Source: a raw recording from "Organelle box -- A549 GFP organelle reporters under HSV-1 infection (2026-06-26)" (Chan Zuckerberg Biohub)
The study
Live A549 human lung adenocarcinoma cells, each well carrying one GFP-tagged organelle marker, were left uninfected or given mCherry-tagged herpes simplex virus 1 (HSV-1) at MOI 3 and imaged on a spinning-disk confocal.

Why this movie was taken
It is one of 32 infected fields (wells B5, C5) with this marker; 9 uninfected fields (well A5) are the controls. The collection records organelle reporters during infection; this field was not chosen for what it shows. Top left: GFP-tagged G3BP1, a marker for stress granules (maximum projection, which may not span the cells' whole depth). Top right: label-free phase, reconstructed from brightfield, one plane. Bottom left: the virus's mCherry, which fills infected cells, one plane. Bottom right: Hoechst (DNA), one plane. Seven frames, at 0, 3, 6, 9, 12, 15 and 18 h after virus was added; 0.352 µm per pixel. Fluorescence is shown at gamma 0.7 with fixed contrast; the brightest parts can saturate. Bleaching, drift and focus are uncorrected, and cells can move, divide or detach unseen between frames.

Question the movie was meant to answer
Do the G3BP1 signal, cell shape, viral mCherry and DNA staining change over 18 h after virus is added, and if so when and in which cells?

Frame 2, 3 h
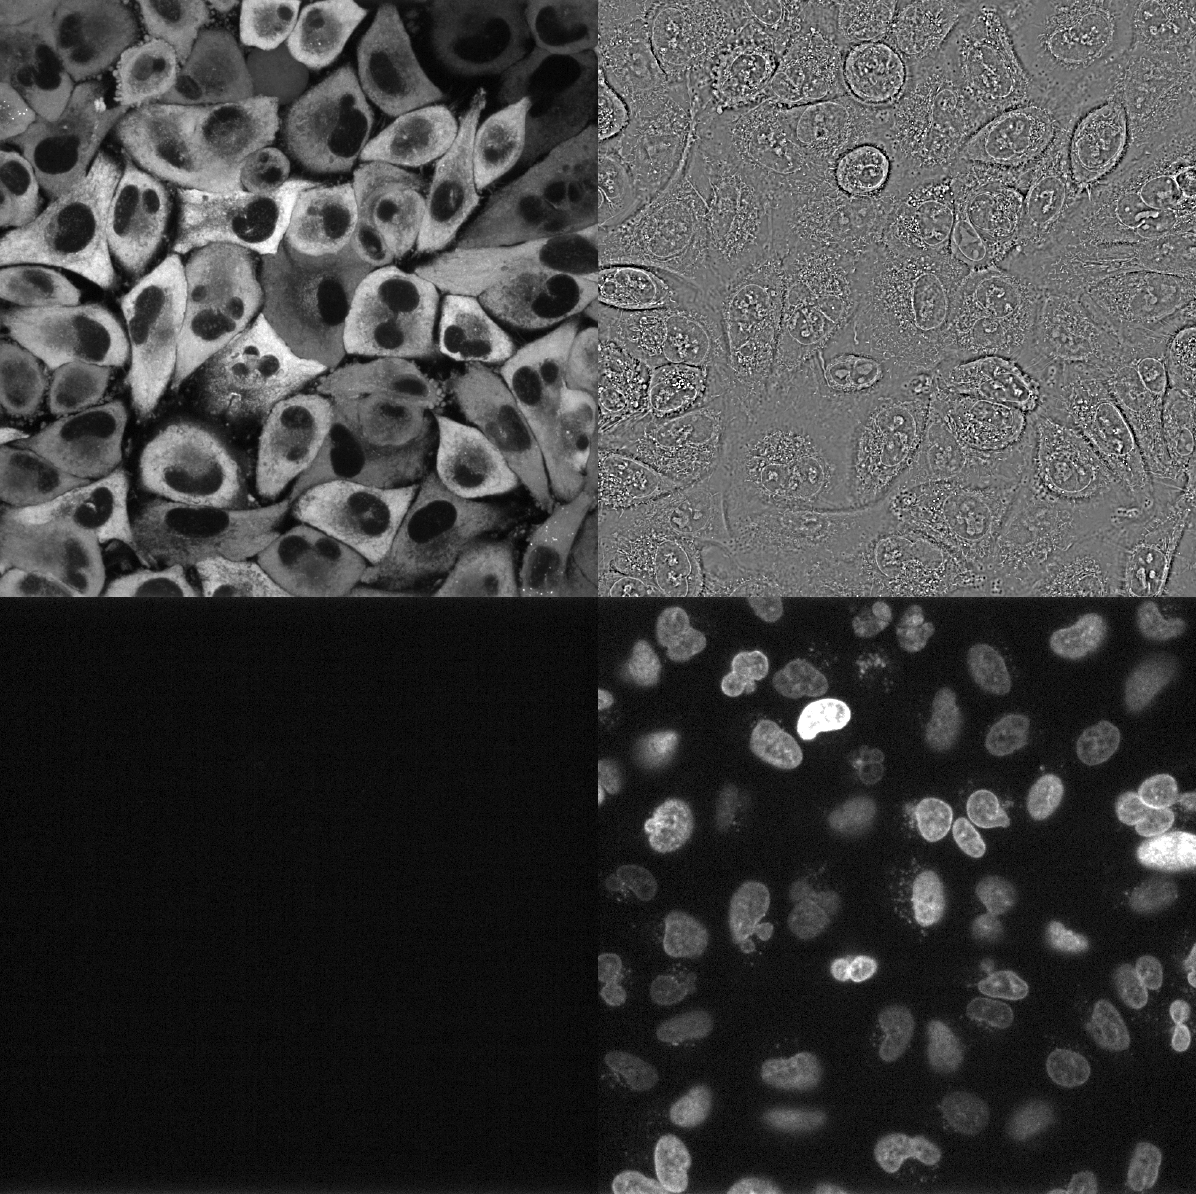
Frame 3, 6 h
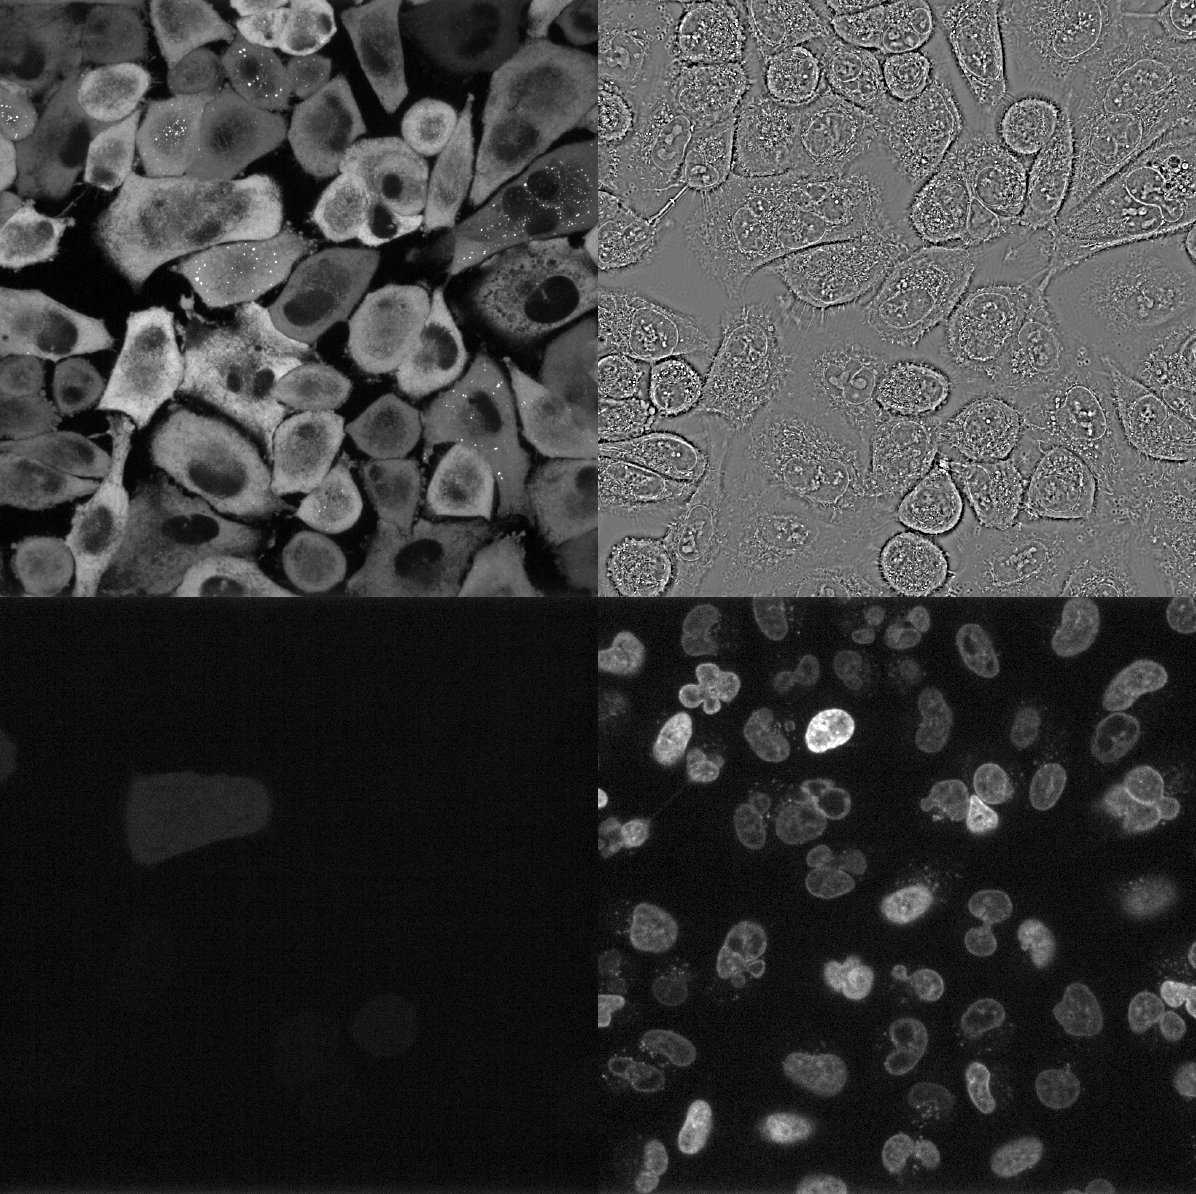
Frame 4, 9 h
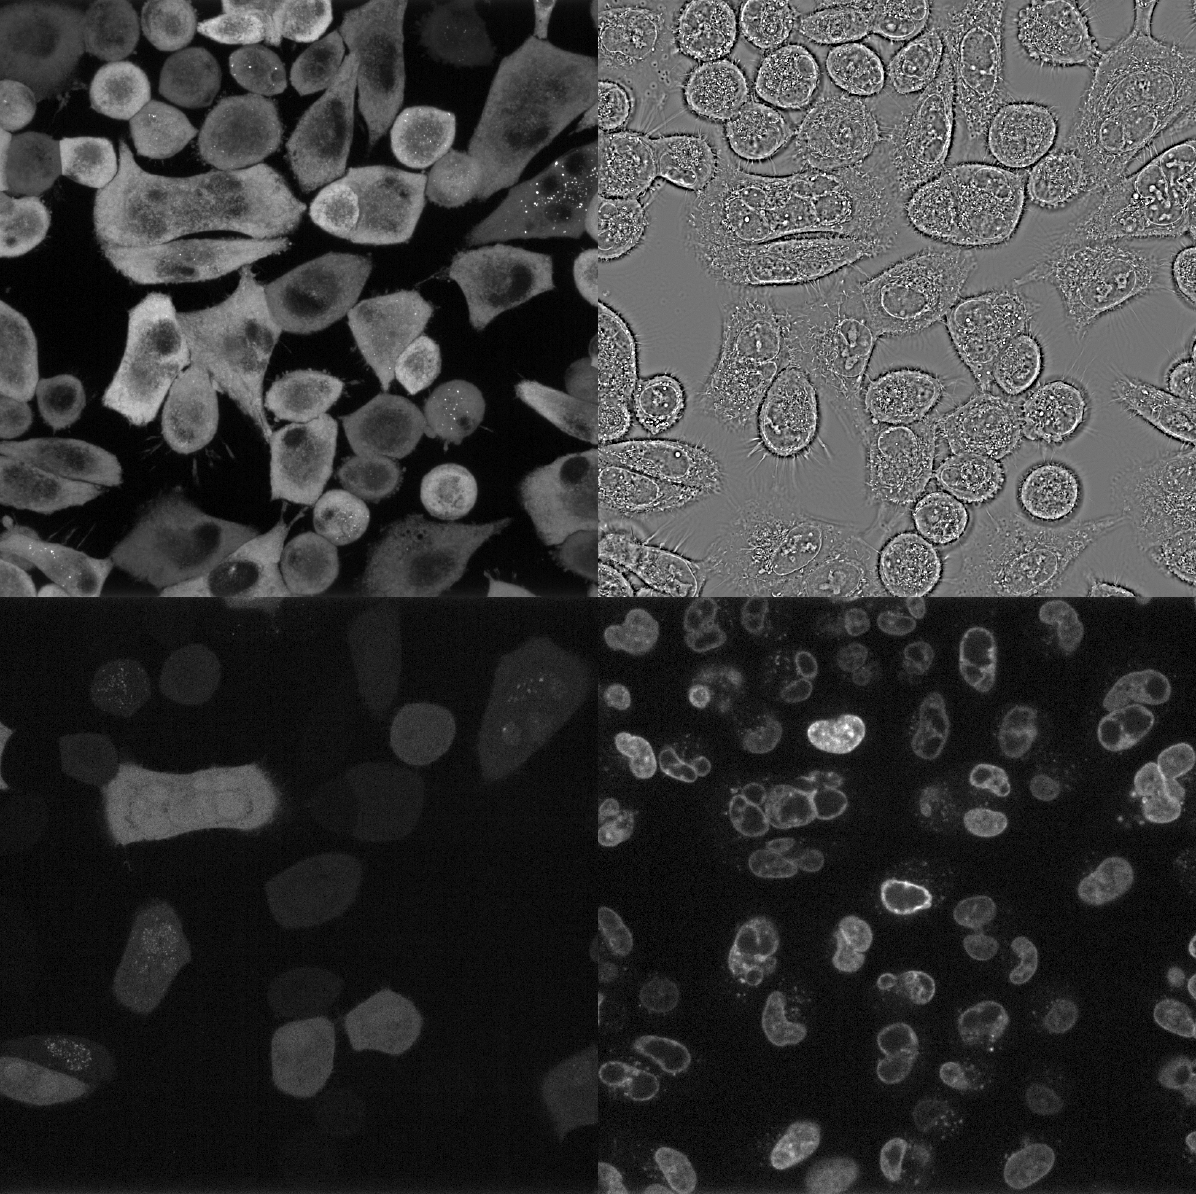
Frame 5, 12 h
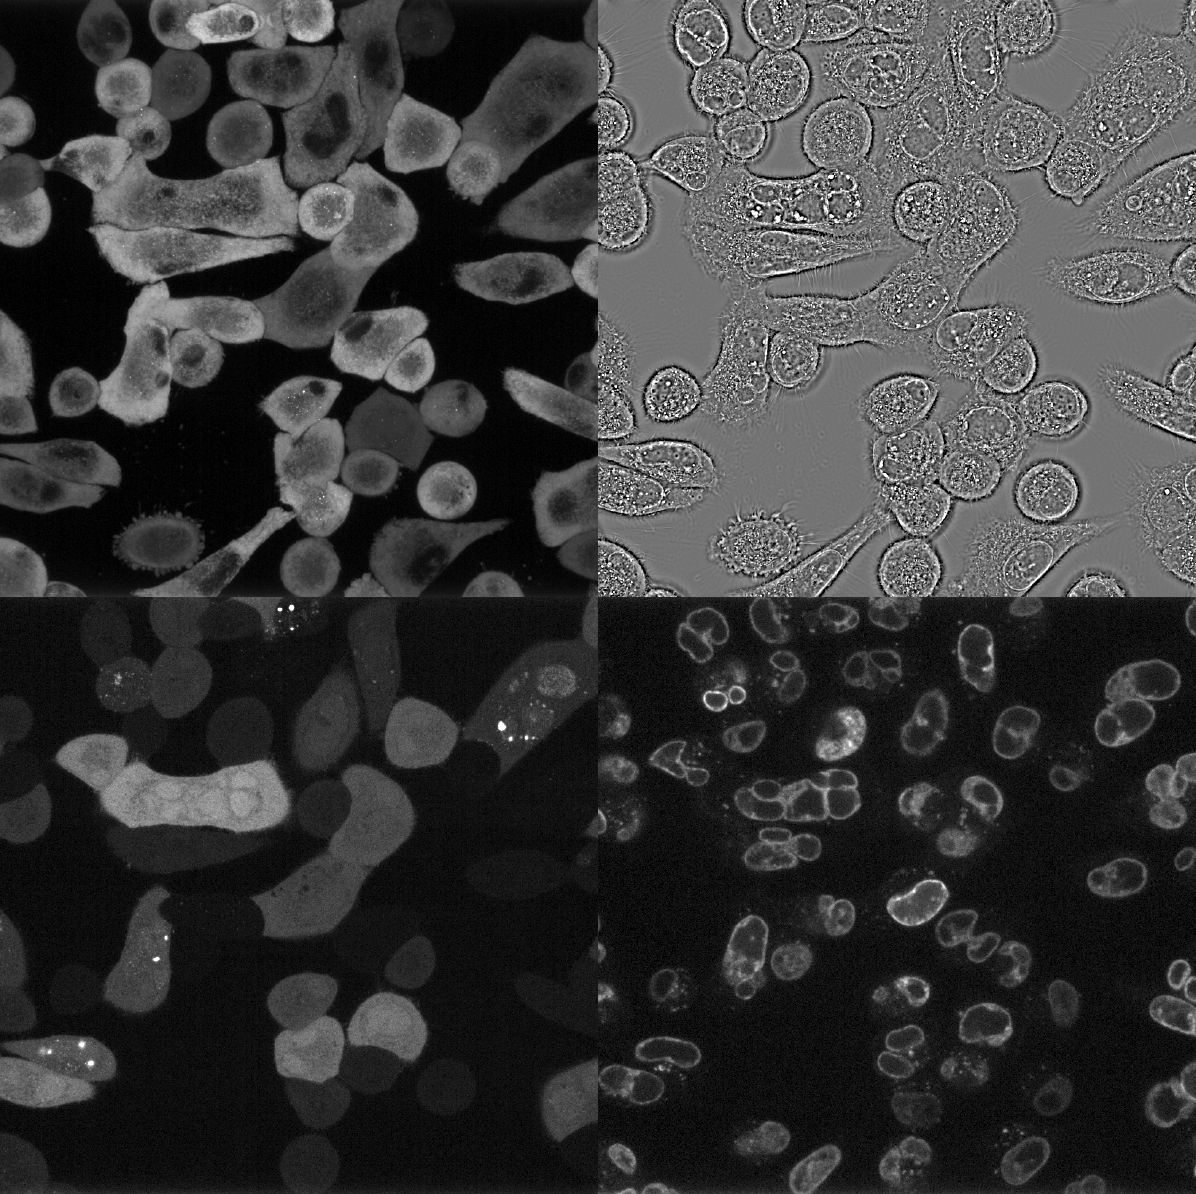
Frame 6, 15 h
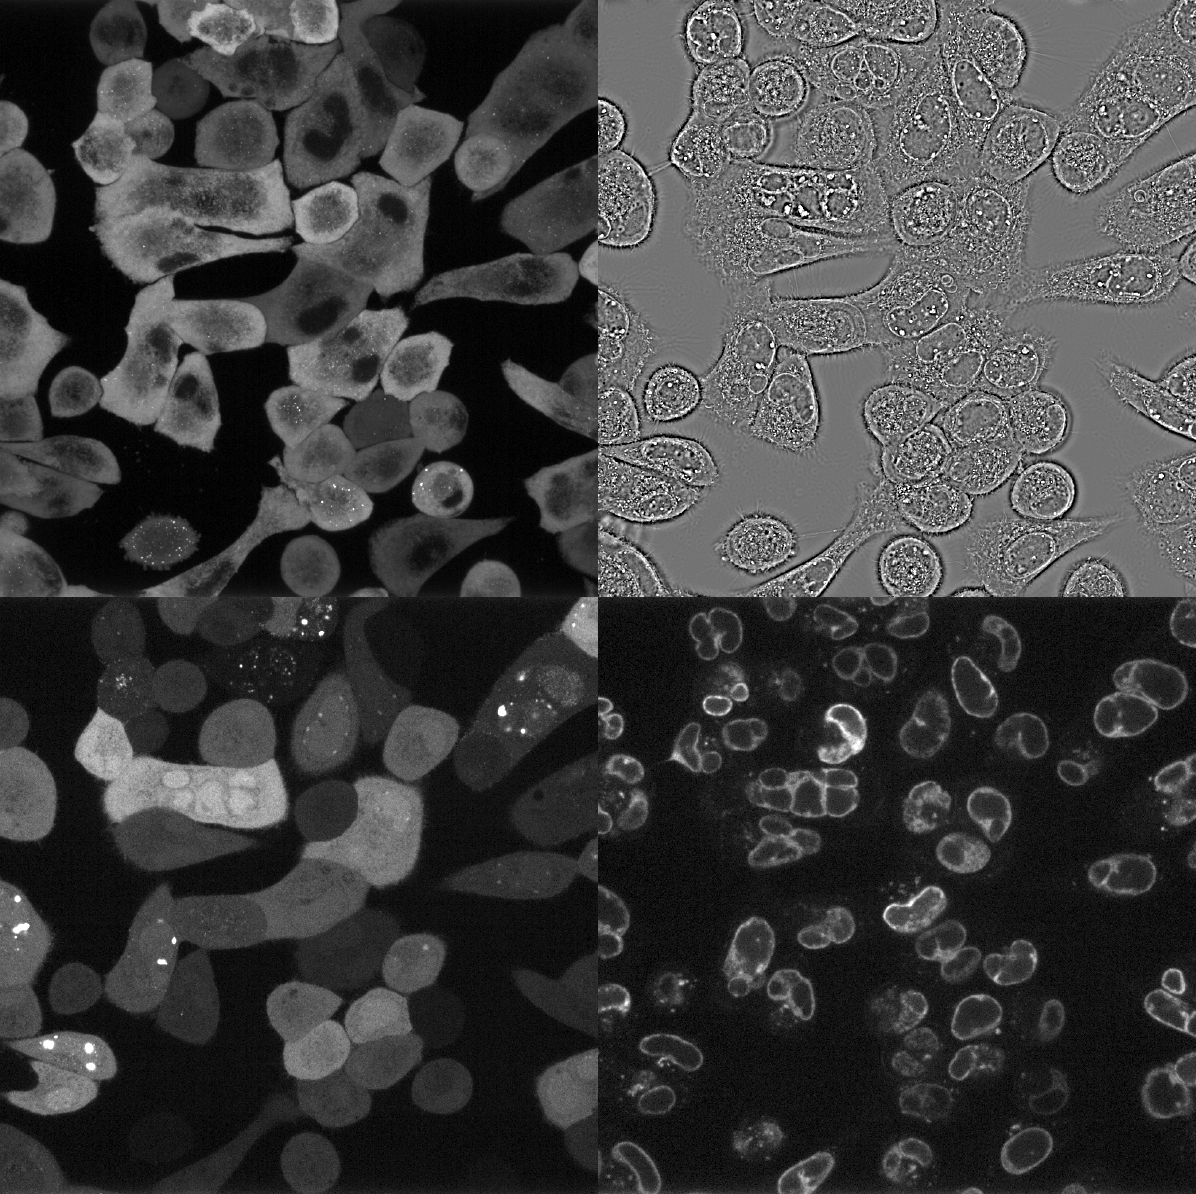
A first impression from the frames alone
G3BP1 granules come before detectable mCherry and then disperse in the same cells. Frames: both cells carry bright G3BP1 puncta at 6 h without clear mCherry. The lower cell has mostly cleared them by 9 h and the right-edge cell by 12 h, and mCherry becomes detectable at about 12 and 15 h respectively. Inference: the granules mark an early stage of productive infection, before viral countermeasures build up, or a translation stall that delays mCherry. If so, 'granule-positive' and 'mCherry-positive' are successive states of one cell, and a single fixed time point would wrongly read them as mutually exclusive. Known: HSV-1 ICP34.5, Us11 and vhs oppose dsRNA-driven stress responses, and A549 cells can make RNase L-dependent G3BP1 bodies that are not canonical stress granules. Two tracked cells are few.

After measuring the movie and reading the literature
Granules appear in herpes-infected cells before viral signal
In four fields of lung cells given herpes simplex virus, clumps of the stress protein G3BP1 were called at fewer than one nucleus in ten at 6-9 hours, almost always before that cell showed the virus's red marker; two followed cells then lost the clumps and turned red, but other cells kept or gained clumps while red.

HSV-1 carries proteins that oppose the stress response, and two wild-type strains are reported not to accumulate stress granules. The first reader nevertheless saw G3BP1 puncta in two cells before viral mCherry.

The observation holds in both. Nuclear shape lets them be followed from 6 to 15 h. The lower cell has nine granules at 6 h, one at 9 h and none later; mCherry is at background at 6 h and unmistakable at 12 h. The right-edge cell has 27, 18 and 2 at 6, 9 and 12 h; mCherry is weakly detectable at 12 h, earlier than stated.

The early granules repeat in three more infected fields from two wells. Automated calls rise from 2 of 265 nuclei at 0 h to 26 of 279 at 6 h; two uninfected fields from one sparser well give 2 of 157 at 6 and 9 h.

The strict sequence does not hold. By 15-18 h, 29 of 31 granule-positive nuclei were mCherry-positive, and granules had not returned to baseline. One such cell is in the main movie. Elsewhere three tracked cells kept granules while turning red, and one stayed granular and nearly dark from 6 to 15 h.

Nearly every cell is red by 18 h, so is the early order trivial? At 6 h exclusion is not significant (p = 0.145). At 9 h, 1 of 23 granule-positive nuclei was red against 111 of 253 others (p = 8e-5, optimistic because nuclei are not independent). Of dark granule nuclei at 9 h that could be linked, 10 of 13 were red by 15 h, so one of the reader's refutations is not met; but 8 of 22 were lost to linking. They trailed granule-free neighbours: 5 of 14 against 72% of 92 at 12 h. That lag fails with the strictest detector and is uncorrected for multiple settings, so it is suggestive only.

Thus granule-positive and mCherry-positive can be successive states, and one time point could mislead, but they are not consistently separate. Projection and rounding could exaggerate clearing, and single-plane mCherry could delay apparent onset; they are unlikely to make discrete bright puncta.

Mechanism is untested. Granules might delay the virus, or slow infections might simply linger with them. Granules formed before infection, as in calicivirus bystanders, remain possible. Small round bodies could be RNase L-dependent, but nothing here decides it.

The record reports no such result. The nearest opened paper counts GFP-G3BP1 granules 24-36 h after HSV-1. What is left as new is single-cell timing against a viral reporter, in few cells. Dense imaging with an immediate-early reporter and knockouts is the missing test.

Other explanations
The percentages are separate judgements and the rivals overlap.
1. Slow-cell marker (45%): cells with less virus or a later start linger in the early state. For: granule cells are later in mCherry and dimmer in GFP at 9 h (0.139 vs 0.201). Against a pure brightness effect: the lag survives adjustment for current mCherry, GFP and field at two detector settings (p 0.006-0.017 and 0.036-0.058) and is borderline at a third (0.047-0.089), but fails at the strictest (9 nuclei, p 0.18-0.35).
2. Trivial ordering (25%): mCherry covers 98-100% of cell area at 18 h in three fields and 92% in the fourth, so early features precede it. For: no significant exclusion at 6 h. Against: exclusion at 9 h and at 12 h (5/13 vs 206/256, p = 0.0016).
3. Granules in not-yet-infected bystanders (15%), as in feline calicivirus. For: dark cells with red neighbours. Against, weakly: 10 of 13 linked nuclei turn red within 6 h, which does not show they were infected when granules formed.
4. Projection, focus or rounding (15%): a maximum projection can merge puncta and change contrast as cells round, so it may mimic clearing; it is unlikely to create 27 discrete bright spots. One-plane mCherry on an 8-bit, gamma-coded scale may miss weak signal and delay apparent onset. Against: granules remain visible in some rounded red cells.
5. Handling stress (under 10%): uninfected fields lack the rise, but they are sparser and from one well.
6. Two granule types, early and late (not estimated): late granules in red cells may be a different response. Stress granules versus RNase L-dependent bodies is undecided.

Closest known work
Nearest: PMC13431489 (opened, passages). Same: live GFP-G3BP1 cells and HSV-1 induce granules; replication needed, since UV-inactivated virus gives none. Differs: HT1080 cells, MOI 1, rise at 24 and 36 h, population percentages; no tracking against a viral reporter in the passages read.
PMC4810271 (opened, passages): review; HSV-1 F and KOS do not accumulate stress granules, vhs-defective HSV-1 forms them late, HSV-2 blocks arsenite-induced granules from 30 min. Differs: no early spontaneous minority in passages read.
PMC7008361 (opened, passages): small round RNase L-dependent G3BP1 bodies in A549 after poly(I:C); not HSV-1.
PMC13426940 (opened, passages): adenovirus mutants give stress granules or RNase L-like bodies in A549; wild type gives none.
PMC8976915 (opened, passages): granules in uninfected bystanders of feline calicivirus.
PMC6821131 (opened, passages): vhs-null HSV-1 triggers PKR and stress granules in restrictive cells.
PMC4907241: could not be opened.
Left as new: only the timing of granules relative to a viral reporter in individually followed HSV-1-infected cells, in few cells.

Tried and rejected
Whole-field spot counts did not separate infected from uninfected, because they count GFP texture and perinuclear specks; replaced by scattered-cluster calls.
At the looser threshold the cluster test still fired on 9 groups in 14 uninfected frames, so false positives exist.
First tracking run returned no output; fixed and rerun.
Linking covered 184/279, 193/276 and 210/269 nuclei. Link-error proxy (bright cell turning dark): 1/4 at 6 h, 0/63 at 9 h, 0/126 at 12 h. It is uninformative at 6 h.
The lag test failed at the strictest detector setting (p 0.18-0.35) and per-field granule groups are only 2, 4, 2 and 6 nuclei. Results were not corrected for the 12 settings tried.
Nuclei were not merged into cells, so multinucleate cells can count more than once. Fields may overlap; only two infected wells.

